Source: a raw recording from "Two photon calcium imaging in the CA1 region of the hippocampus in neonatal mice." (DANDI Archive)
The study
The authors image hippocampal CA1 by two-photon microscopy in unanaesthetised, head-fixed mouse pups aged 5 to 12 days, usually recording spontaneous movements too. They ask how pyramidal cell and interneuron activity relates to the pup's own movements, and whether this changes with age.

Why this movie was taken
It is one of many spontaneous-activity recordings, not chosen for what it shows and possibly uneventful. GAD-Cre pup, postnatal day 6, upper pyramidal layer. GCaMP6s (grey, brighter when calcium rises) is virally expressed in pyramidal cells and interneurons; the tdTomato channel marking interneurons is not shown, so the two cannot be told apart by label. One panel, nominally 1 µm per pixel (about 334 x 346 µm). 168 frames over 59.36 s, about 0.36 s apart, each averaging 3 raw frames; motion-corrected, trimmed, lightly smoothed, fixed contrast. Body movements can shift the focal plane. No stimulus. Complex movements: 17.0-18.2, 42.8, 49.3-50.4 s. Startles: 0.8, 11.6, 14.6, 20.5, 22.8, 24.4, 26.6, 29.1, 34.3, 37.3, 56.2 s. Twitches (limbs or tail): 7.9-8.0, 23.2, 24.7, 37.8 s.

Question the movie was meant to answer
Which cells change in brightness during spontaneous behaviour, when, and do these changes bear any relation in time to the recorded movements?

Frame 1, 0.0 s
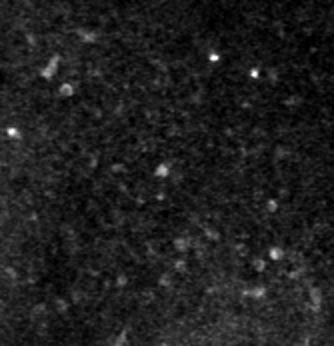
CA1 of this six-day-old pup is a circuit still being wired: pyramidal neurons packed in a cell-body layer, and scattered GABAergic interneurons that regulate them. GCaMP6s in both reports the calcium that enters when a neuron fires; its slow decay stretches a brief burst into a signal lasting a second or more. In other work on newborn rodents, twitches and startles send sensory feedback through the cortex to the hippocampus, where it can trigger early sharp waves and synchronous firing. At this age GABA's action is also in transition, so whether interneurons restrain or help recruit their neighbours is unsettled. The recording asks which cells fire, and whether they do so around the pup's movements.

At the start the network is mostly quiet. Most of the layer is near the noise, with a few dim somata, so many silent neurons are probably present but invisible. One cell in the upper left shows a cytoplasmic ring around a dark nucleus, as expected for a sensor excluded from the nucleus. A few small, compact cells are much brighter; they may be firing, or simply carry high resting calcium or heavy, filled expression, which one frame cannot separate. An elongated profile nearby could be a soma with its proximal dendrite. The first listed startle comes at 0.8 s.

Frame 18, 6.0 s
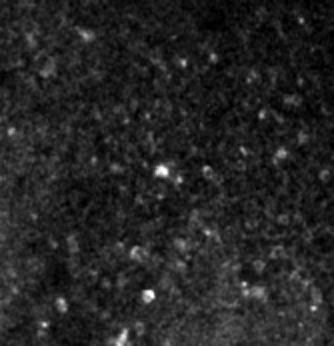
A scattered group of CA1 neurons becomes active in turn between about 5 and 6.5 s, with no listed movement between the 0.8 s startle and the twitch at 7.9 s. This looks like internally generated population activity, perhaps an early network burst spread by recurrent, GABAergic or entorhinal input, although an unscored movement is possible. One lower cell leads: it appears as a cytoplasmic ring by 5.0 s, peaks at 5.3-5.7 s and is already fading by 6.0 s, just as the central cell brightens and several dim or unseen somata emerge across the layer. The cells therefore fire in sequence rather than in one synchronous volley. Steady landmarks stay in place, which argues against a large focal shift, though a small one could add to the change.

After the startle the response was sparse: by 1.1 s one compact upper cell had brightened sharply and a faint ring had appeared lower down. The three bright compact cells then faded over seconds, so their initial brightness was at least partly elevated calcium, not just heavy expression.

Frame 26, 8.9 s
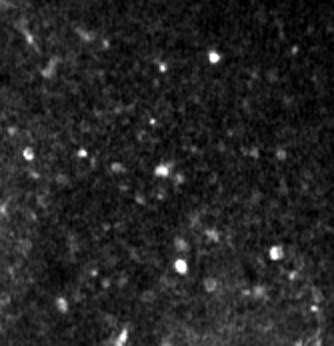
Just after the 7.9-8.0 s twitch, a sparse, scattered set of CA1 neurons becomes active together. Between 7.8 and 8.5 s, a lower-central cell, a compact upper cell, a smaller upper neighbour and a ring-shaped cell near the left edge jump from near background to bright. Two more small profiles follow by 8.9 s. That order and delay fit sensory feedback from the limb or tail reaching the hippocampus, but one pairing could be chance. Steady landmarks hold their position, so a focal shift is unlikely to explain such selective brightening.

Other neurons were active before the twitch. A right-hand cell flared at 6.4 s and faded by 8.5 s, an elongated upper-left process lit at 7.1 s, and a lower-right ring rose at 7.1 s, then brightened further after the twitch. The lower cell that led the 6 s event had largely faded by 7.8 s. The twitch-associated group is thus mostly different cells, probably added to ongoing, staggered spontaneous firing.

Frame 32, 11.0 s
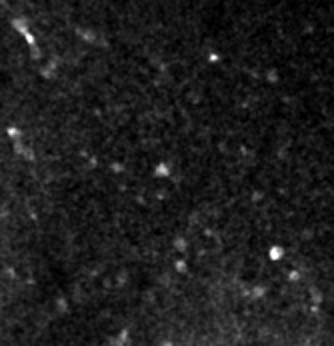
The twitch-associated group is now falling silent, while a few other CA1 cells fire with no listed movement between 8.0 and 11.6 s. The lower-central cell, the ring near the left edge and several compact cells fade steadily over about two seconds, as expected if each fired one brief burst and GCaMP6s then decayed. The lower-right ring stays bright, so it probably keeps firing or clears calcium slowly.

The elongated upper-left profile lights again, along its whole length, between 8.9 and 9.2 s, then dims slowly. This suggests one cell with calcium rising almost together in its soma and process. Its hollow lower end could be the nucleus-free soma; its shape hints at an interneuron but does not prove it. It rises over a second after the twitch, making spontaneous or recurrent drive more likely than direct feedback. A small cell at the left edge climbs gradually from about 9.6 s, and another beside the lower-right ring brightens around 9.6 s, showing staggered rather than synchronous activity.

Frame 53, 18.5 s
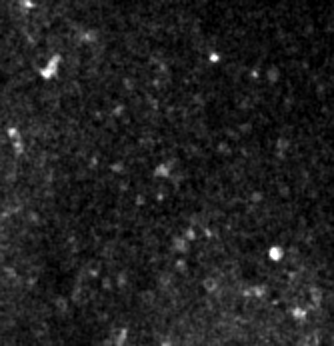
CA1 keeps firing in small, changing groups, and most of the recruitment now follows movements. One compact cell near the top edge lights at 11.7 s, within a frame of the 11.6 s startle, and the compact upper cell follows by 12.1 s; both then fade. A smaller cell to the right of the compact one climbs between 12.1 and 12.8 s and is still bright at 13.5 s, a slower start that suggests delayed feedback or recurrent drive. By 14.9 s, just after the 14.6 s startle, the lower-central cell, the compact upper cell, a right-hand cell and several lower somata brighten together. Other cells, including one at lower left, join only by 15.6-16.0 s, before the next listed movement. Sensory feedback could recruit the first cells each time, with recurrent activity extending the response.

As the complex movement begins, the upper-left cell changes from a compact profile to a broad ring at 17.1 s and then reverts, so the plane probably shifted for that frame. The compact upper cell rises again at 17.4 s, and a small cell above the lower-central pair flares by 17.8 s. By 18.5 s the upper-left cell is bright with others at the top edge, left edge and lower right, consistent with firing during or after movement. The bright lower-right cell dimmed at 13.5 s and recovered, supporting repeated bursts.

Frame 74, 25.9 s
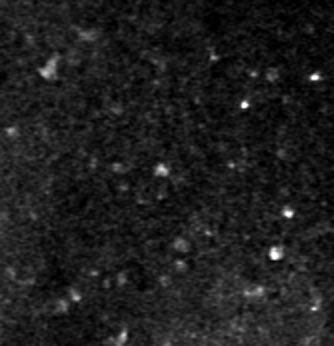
CA1 keeps passing activity between small sets of neurons as startles and twitches come close together. The cells lit at 18.5 s fade by 19.9 s, except the persistently bright lower-right cell, while one upper-right cell lights before the 20.5 s startle. The compact upper cell brightens again by 21.0 s, after that startle, and at 23.1 s, after the 22.8 s startle, falling for about two seconds each time. A faint lower ring brightens with it at 21.0 and 23.5 s, as it did after the 14.6 s startle. Repeated rises with slow decays fit sensory feedback to particular cells better than focal shifts.

Other cells follow a different schedule. A lower-left cell fires by 22.4 s, just before the 22.8 s startle, while a compact lower-central cell and a ring near the bottom edge light only by 23.5 s. By 24.9 s the ring has largely faded but the lower-left cell has rebrightened, suggesting a second burst around the 24.4-24.7 s startle and twitch. The compact upper cell does not respond to those movements and keeps dimming, so recruitment is not obligatory. Instead two upper-right cells light at 25.2 s and one further down at 25.6 s, half a second to a second after the twitch, so delayed feedback or spontaneous drive could explain them.

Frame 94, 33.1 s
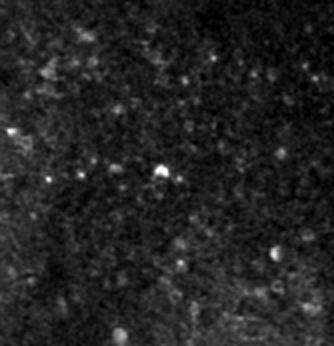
CA1 moves from sparse firing around startles to a broader event with no listed movement near it. The compact upper cell is bright at 27.0 s, after the 26.6 s startle, dims by 28.4 s, then brightens at 29.1-29.5 s, with the 29.1 s startle. It has now done this after most of the listed movements so far, so sensory feedback is a better explanation than chance. The lower-central cell also rises by 27.0 s, stays bright until about 28.8 s and then decays over several seconds, so recurrent drive or a longer burst probably prolongs its firing beyond the startle.

Activity is low by 32.0 s. The central cell flares from 32.7 s, small cells to its left light up by 33.1 s, and faint somata and rings emerge across the layer, more than three seconds after the last startle and before the one at 34.3 s. The compact upper cell stays dim throughout, unlike after movements. This suggests an internally generated burst. However, the upper-left profile loses its shape and the bottom-edge cell is replaced by a round ring from 32.7 s, so an unscored movement shifting the plane may contribute.

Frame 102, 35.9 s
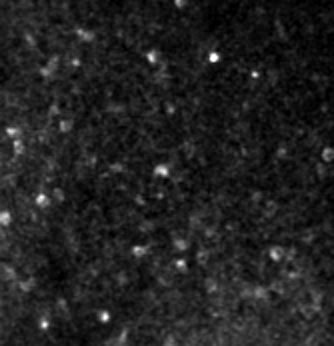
CA1 passes from a staggered local sequence into activity that follows a startle. The 33.1 s event does not end as one synchronous burst: a left-edge cell and a small cell left of the central one are bright by 33.4 s, then another just below them by 34.1 s, all before the 34.3 s startle. The earliest small cells are already fading, while the central cell decays over more than two seconds. Recurrent drive could produce this spread.

After the startle, the compact upper cell rises at 34.5 s and is very bright by 34.8 s together with the lower-central cell, the faint lower ring and the small cell to the compact cell's right; a soma to its left follows by 35.2 s. The compact and lower-central cells and the ring also lit after the 7.9 s twitch and several startles, strengthening the case for sensory feedback to particular cells. The leftward soma is not the small cell that lit near there after the twitch, so the rest of the group changes. Other cells follow at 35.5-35.9 s, including left, lower-left and right-edge somata, perhaps through delayed recruitment. The bottom-edge profile changes shape between 33.4 and 34.5 s, so plane shifts may add to some changes.

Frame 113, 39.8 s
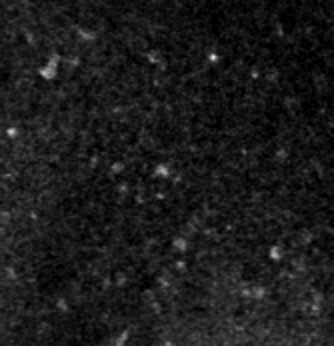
The cells recruited after the 34.3 s startle fall silent, then a smaller set fires around the next movements. The right-edge ring has nearly gone by 36.6 s, and the left and lower-left somata fade by 37.3 s, consistent with GCaMP6s decay after brief bursts.

At 37.7 s, after the 37.3 s startle but just before the listed 37.8 s twitch, the compact upper cell rebrightens and a lower-right ring and a cluster near that corner emerge. The compact cell's smaller neighbour is stronger by 38.4 s. This repeat strengthens the case for preferred recruitment after startles, although brief focal movement may contribute to the cluster.

The elongated upper-left cell and a small cell beside it light only between 37.7 and 38.4 s, so delayed startle feedback, twitch feedback or recurrent drive could explain them. The elongated cell fades slowly, and by 39.8 s its lower end looks hollow, supporting a soma with an attached process. Most others are dim again.

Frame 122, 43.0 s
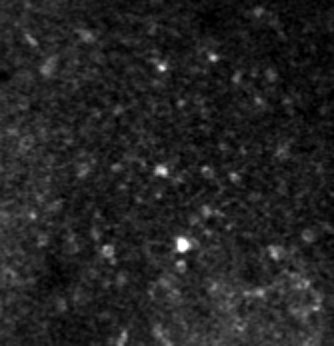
CA1 goes from near quiet to a broad burst around the complex movement listed at 42.8 s, and some of its cells fire before that movement. Between 39.8 and 41.9 s, the elongated upper-left cell and the left-edge cell decay as calcium clears, while the upper of the two lower-central somata stays dim. By 42.3 s, about half a second before the listed movement, that soma has become the brightest in the field, and a small cell to the lower left of the compact upper cell and spots near the lower-right corner have also lit. The lead spans more than one frame, so sensory feedback from this movement cannot have started these cells; an internal burst, shared motor-related drive or an earlier unscored movement could.

By 43.0 s the compact upper cell itself has begun to rise, and a ring-shaped cell at lower left and cells right of centre have joined, with fainter somata. These are late enough for sensory feedback. A plane shift may contribute to the fainter additions, because the lower-right cell dims and a new bottom-edge ring appears. It is unlikely to explain the lower-central flare, since the cell just below changes little.

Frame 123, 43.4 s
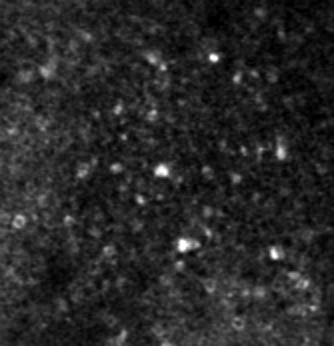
The burst around the 42.8 s movement widens to more CA1 neurons, partly perhaps through a small shift in focal plane. The compact upper cell, which has followed most earlier movements, is now bright. A right-hand cell with a short process flares, the lower-right cell and the cell touching the upper lower-central soma brighten, and small somata left of and above the central cell emerge. The central and lower-central cells stay bright, so the newcomers fit delayed recruitment by recurrent drive or sensory feedback about half a second after the movement.

The plane may have moved slightly: the elongated upper-left profile blurs even as it brightens, a faint corner profile and a dim right-edge ring weaken within 0.36 s, and crisp rings appear at the left and bottom edges. Some of those rings may be somata moved into focus rather than newly firing. One of the small cells left of the central one also lit at 33.1 s, when the upper-left profile likewise lost its shape, so that event may also reflect an unscored movement, rather than a purely internal burst.

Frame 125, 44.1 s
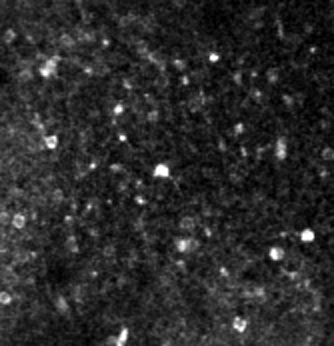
CA1 firing continues about a second after the 42.8 s movement, passing to new cells as some earlier ones fade. The clearest recruit lies just above and outward from the bright lower-right cell: barely visible at 43.4 s, it is a dim ring at 43.7 s and intensely bright by 44.1 s. Its neighbour barely changes, so calcium entry from a burst explains this better than a focal shift. Recurrent drive or prolonged sensory feedback could recruit it this late. The small cells above and left of the central neuron brighten stepwise, while that neuron stays bright, probably still firing.

The upper lower-central soma dims after 43.7 s, losing about a third of its signal in one frame. Other brief transients here decay as fast, so the end of its burst can account for this. Thin processes come into view and the upper-left profile regains its shape, so the plane may still be moving a little. The new left-side cell, abruptly bright at 44.1 s, and the brighter bottom-edge ring could therefore reflect firing, refocusing or both.

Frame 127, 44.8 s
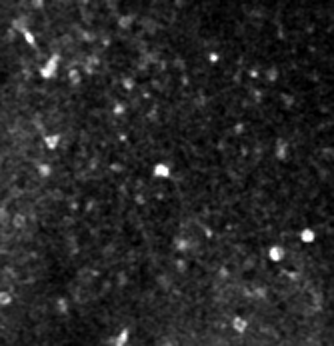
The burst around the 42.8 s movement is waning in most CA1 neurons, but two cells join as late as two seconds after it. A spindle-shaped cell near the upper-left corner, at most a faint trace at 44.4 s, is bright by 44.8 s with thin processes at both ends. It has the place and shape of the corner profile that lit at 7.1 s, with no listed movement before it, so it appears to be a repeat burst from one cell with its own timing. A compact soma below the triangular left-side cell brightens in the same step. Nearby profiles hold their positions and most are stable or dimming, so bursts probably explain these two, although a slight focal shift could contribute. Recurrent or spontaneous drive is likelier than direct feedback this late. The spindle shape suggests an interneuron without proving it.

The small cells above and left of the central neuron fade stepwise, as expected when firing stops and calcium clears. The central neuron and the lower-right pair stay bright, probably through continued firing or slow decay. The left-side cell now looks triangular with a process, and the upper-left profile is fully elongated again, so the plane may still be settling.

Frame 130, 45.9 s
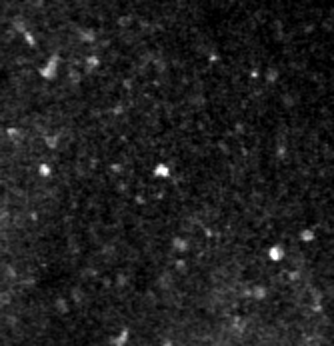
The post-movement burst is dying out across CA1, while a few left-sided neurons still take their turn three seconds after the 42.8 s movement. The triangular left-side cell, the ring near the bottom edge, the compact upper cell and the outer lower-right cell all dim stepwise without moving, as expected when firing stops and calcium clears. The triangular cell's steady fade at constant shape makes firing a likelier cause of its earlier brightening, though refocusing may have helped. The spindle-shaped cell fades within about a second, suggesting a short burst.

The soma below the triangular cell climbs further by 45.1 s and stays bright, so it probably kept firing after 44.8 s. A cell beside the elongated upper-left profile also brightens at 45.1 s, then declines, and a left-edge cell rises gradually through 45.9 s. With no new listed movement, local recurrent or spontaneous drive is likelier than fresh sensory feedback. The central and inner lower-right cells remain bright, consistent with sustained firing or slow calcium clearance.

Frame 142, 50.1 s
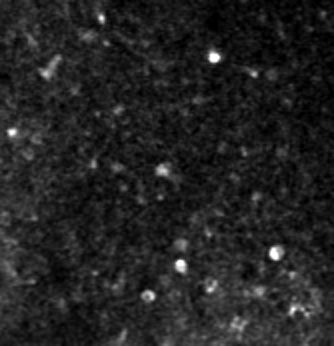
CA1 falls almost quiet as the post-movement burst decays, then a new group of neurons fires during the complex movement of 49.3-50.4 s. Between 45.9 and 48.7 s, the left soma below the triangular cell and the outer lower-right cell fade into background, and the central and inner lower-right cells dim gradually, consistent with firing waning and calcium clearing. The left-edge cell stays bright, suggesting continued firing.

Little fires at 49.4 s beyond slight brightening of the compact upper cell and a faint top-edge cell. By 50.1 s the compact cell, the lower of two adjacent lower-central somata, the top-edge cell and several lower ring-shaped cells are bright, and the inner lower-right cell recovers. Recruitment mostly after movement onset fits sensory feedback, with the compact cell again taking part. The adjacent lower-central soma does not brighten, favouring selective firing there. However, the upper-left profile rounds at 49.4 s and lengthens again, so some rings may have moved into focus.

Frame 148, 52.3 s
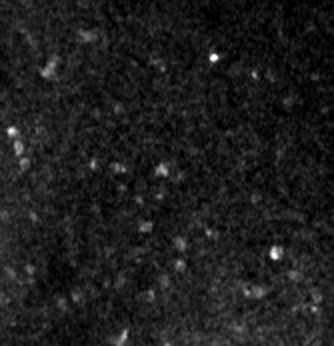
The burst during the 49.3-50.4 s movement passes to further CA1 neurons as the movement ends, then dies away. A small cell left of the central neuron and the lower ring-shaped cell that led the event near 6 s intensify by 50.5 s. A lower-left soma, a pair beneath the left-edge cell and a soma above the ring follow by 50.8 s, and another lower-left cell is brighter by 51.2 s. Delayed sensory feedback or recurrent drive could produce this staggered order. The small cell also lit near 33.4 and 44.1 s, hinting at a recurring local group.

Most recruits then dim over about a second without changing position, consistent with brief bursts and calcium clearance, while the inner lower-right cell stays bright. The faint lower ring that brightened with the movement also fades gradually, as calcium would, rather than dropping out of focus. The left-edge cell dims by 51.2 s then recovers, so a small plane shift there is possible. The pair beneath it outlasts that recovery, so refocusing alone is unlikely to explain them.

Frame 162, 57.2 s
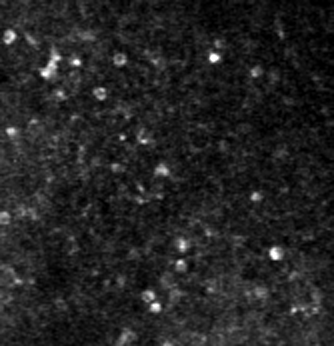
CA1 drops to near quiet, fires briefly without a listed movement, then becomes broadly active after the 56.2 s startle. By 54.0 s the compact upper cell and inner lower-right cell have dimmed markedly as calcium clears. A lower ring-shaped cell appears at 54.7 s, and by 55.1 s it and the upper of the two lower-central somata are bright. This is more than four seconds after the last listed movement, and the compact upper cell stays dim, so spontaneous or recurrent drive is likely.

After the startle the compact upper cell begins to rise by 56.5 s, ahead of most other cells, and by 57.2 s it and its smaller right-hand neighbour are active again, as after earlier startles, strengthening the case for preferred recruitment by sensory feedback. The inner lower-right cell recovers, the elongated upper-left cell flares with several ring-shaped neighbours, and two lower cells light beside the faded ring. The lower of the lower-central somata brightens while the upper one decays, which favours selective firing. The bottom-edge profile has rounded, however, so refocusing may add some rings.

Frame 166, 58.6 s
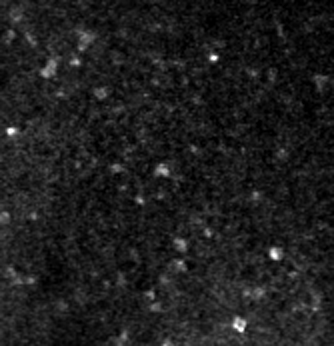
The burst after the 56.2 s startle is dying out across CA1, while a few neurons still fire in turn. The ring-shaped upper-left cells and the two lower cells beside the faded ring dim stepwise in place, as expected when firing stops and calcium clears. That steady fade makes firing a likelier cause of their brightening than refocusing. The elongated upper-left cell's process dims before its soma, which shows a hollow nuclear region at 58.3 s; faster clearance in the thinner process could explain this, though a small focal change could too.

A triangular right-edge cell emerges at 57.6 s, peaks at 57.9 s, then fades. The bottom-edge ring that fired at 23.5 and 44.1 s, unseen at 57.6 s, is bright by 57.9 s and brightest at 58.3 s while its neighbours dim, favouring a burst. The left-edge cell also brightens. With no listed movement for over a second, recurrent or spontaneous drive probably recruits them, although delayed startle feedback remains possible.

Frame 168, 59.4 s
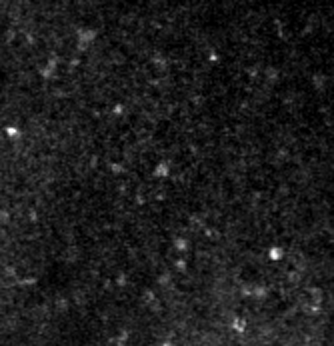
CA1 is settling toward quiet three seconds after the 56.2 s startle, as calcium clears from the cells that fired. The compact upper cell, the elongated upper-left cell, the triangular right-edge cell and the bottom-edge ring all dim in place; the last held its brightness only briefly, as after a short burst. The left-edge and inner lower-right cells remain bright, suggesting continued firing or slow clearance.

One small upper-left cell brightens stepwise, from a faint trace at 58.6 s to distinct at 59.4 s, so spontaneous or recurrent drive probably recruits it. A dim ring just above it nearly disappears by 59.0 s, perhaps too fast for GCaMP6s decay, so a slight focal change may contribute.

Across the recording, the compact upper cell and a fainter lower ring give the best evidence for movement-related recruitment: nearly every listed movement was followed within about half a second by a rise in both, and neither rose clearly at other times. Other groups fired without listed movements, so movement is one trigger among several.

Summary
CA1 pyramidal neurons and interneurons fire in small, changing groups, and GCaMP6s reports each burst as a rise within a frame or two followed by a decay over one or more seconds. Here most of the layer stayed dim while scattered cells took turns. A group became active in sequence from about 5 to 6.5 s with no listed movement nearby, and a largely different group followed the 7.9 s twitch. Sparse activity accompanied most startles from 11.6 to 29.1 s. A broader event from 32.7 s had no listed movement near it, though a plane shift may have contributed. The widest burst surrounded the 42.8 s movement: a few cells were lit by 42.3 s, before it, many more joined until about 45 s, and most faded by 48.7 s. Smaller bursts accompanied the 49.3-50.4 s movement and followed the 56.2 s startle, and a few cells fired at 54.7-55.5 s with no listed movement. By 59.4 s most cells were dim again. Sensory feedback probably recruits some cells, and recurrent or spontaneous drive others. In newborn rats, too, early sharp waves can be evoked by somatosensory input but also arise without movement (PMC10217913).

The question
The movie largely answers this, for one pup and one minute. The compact upper cell gives the best link to movement. It rose 14 times, at 1.1, 8.2, 12.1, 14.9, 17.4, 20.6, 23.1, 27.0, 29.1, 34.5, 37.7, 43.0, 49.4 and 56.5 s, each time within half a second after a listed movement or group of movements. Only the 24.4-24.7 s startle and twitch failed to raise it. It was also bright at 0 s, presumably from activity before the clip. A faint lower ring followed nearly the same movements, and rises of the elongated upper-left cell, the lower of the two lower-central somata, the inner lower-right cell and the small cell right of the compact one nearly all followed movements too. Their slow decays fit calcium better than brief plane shifts, although shifts during movement may add to the rises.

Across about 200 profiles, half of all brightenings began between 0.2 s before and 0.8 s after a listed movement, against about a quarter when the movement times were shifted along the recording. The other half did not: cells fired near 5-6, 33 and 55 s without listed movements, and the first cells of the 42.8 s burst led the movement by about half a second. Movement is therefore one trigger among several. The rise after movement fits sensory feedback, but the movie cannot exclude shared motor-related drive.

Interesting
1. The compact upper cell and the faint lower ring respond to startles, twitches and complex movements alike, while most cells join only some movements. They could receive unusually strong sensory-driven input, as some interneurons might. The timing is clear but the identity is not: the compact profile is smaller than the ring-shaped somata, so it could even be a process. The tdTomato channel, a structural stack and the full recording would test this.

2. Two neighbouring lower-central somata, about 21 µm apart, follow different rules. The lower one brightens clearly at 8.2, 14.9, 27.0, 34.8, 49.8 and 57.2 s, each after a movement. The upper one has two strong bursts, from 42.3 and 55.1 s, neither with a listed movement just before. Neighbours may receive different inputs or be different cell types. I am fairly sure they are separable, but two bursts are few. Longer recordings and cell-type labels would test it.

3. Small cells left of and around the central neuron light in turn near 33-34 and 43-44 s, and one of them again at 50.5 s. They could be a recurrently connected local group. Confidence is low: the order is not the same in the two events, which argues against a fixed sequence, and plane shifts accompany both. Volumetric imaging and shuffled-sequence statistics would test it, and targeted photostimulation could test connectivity.

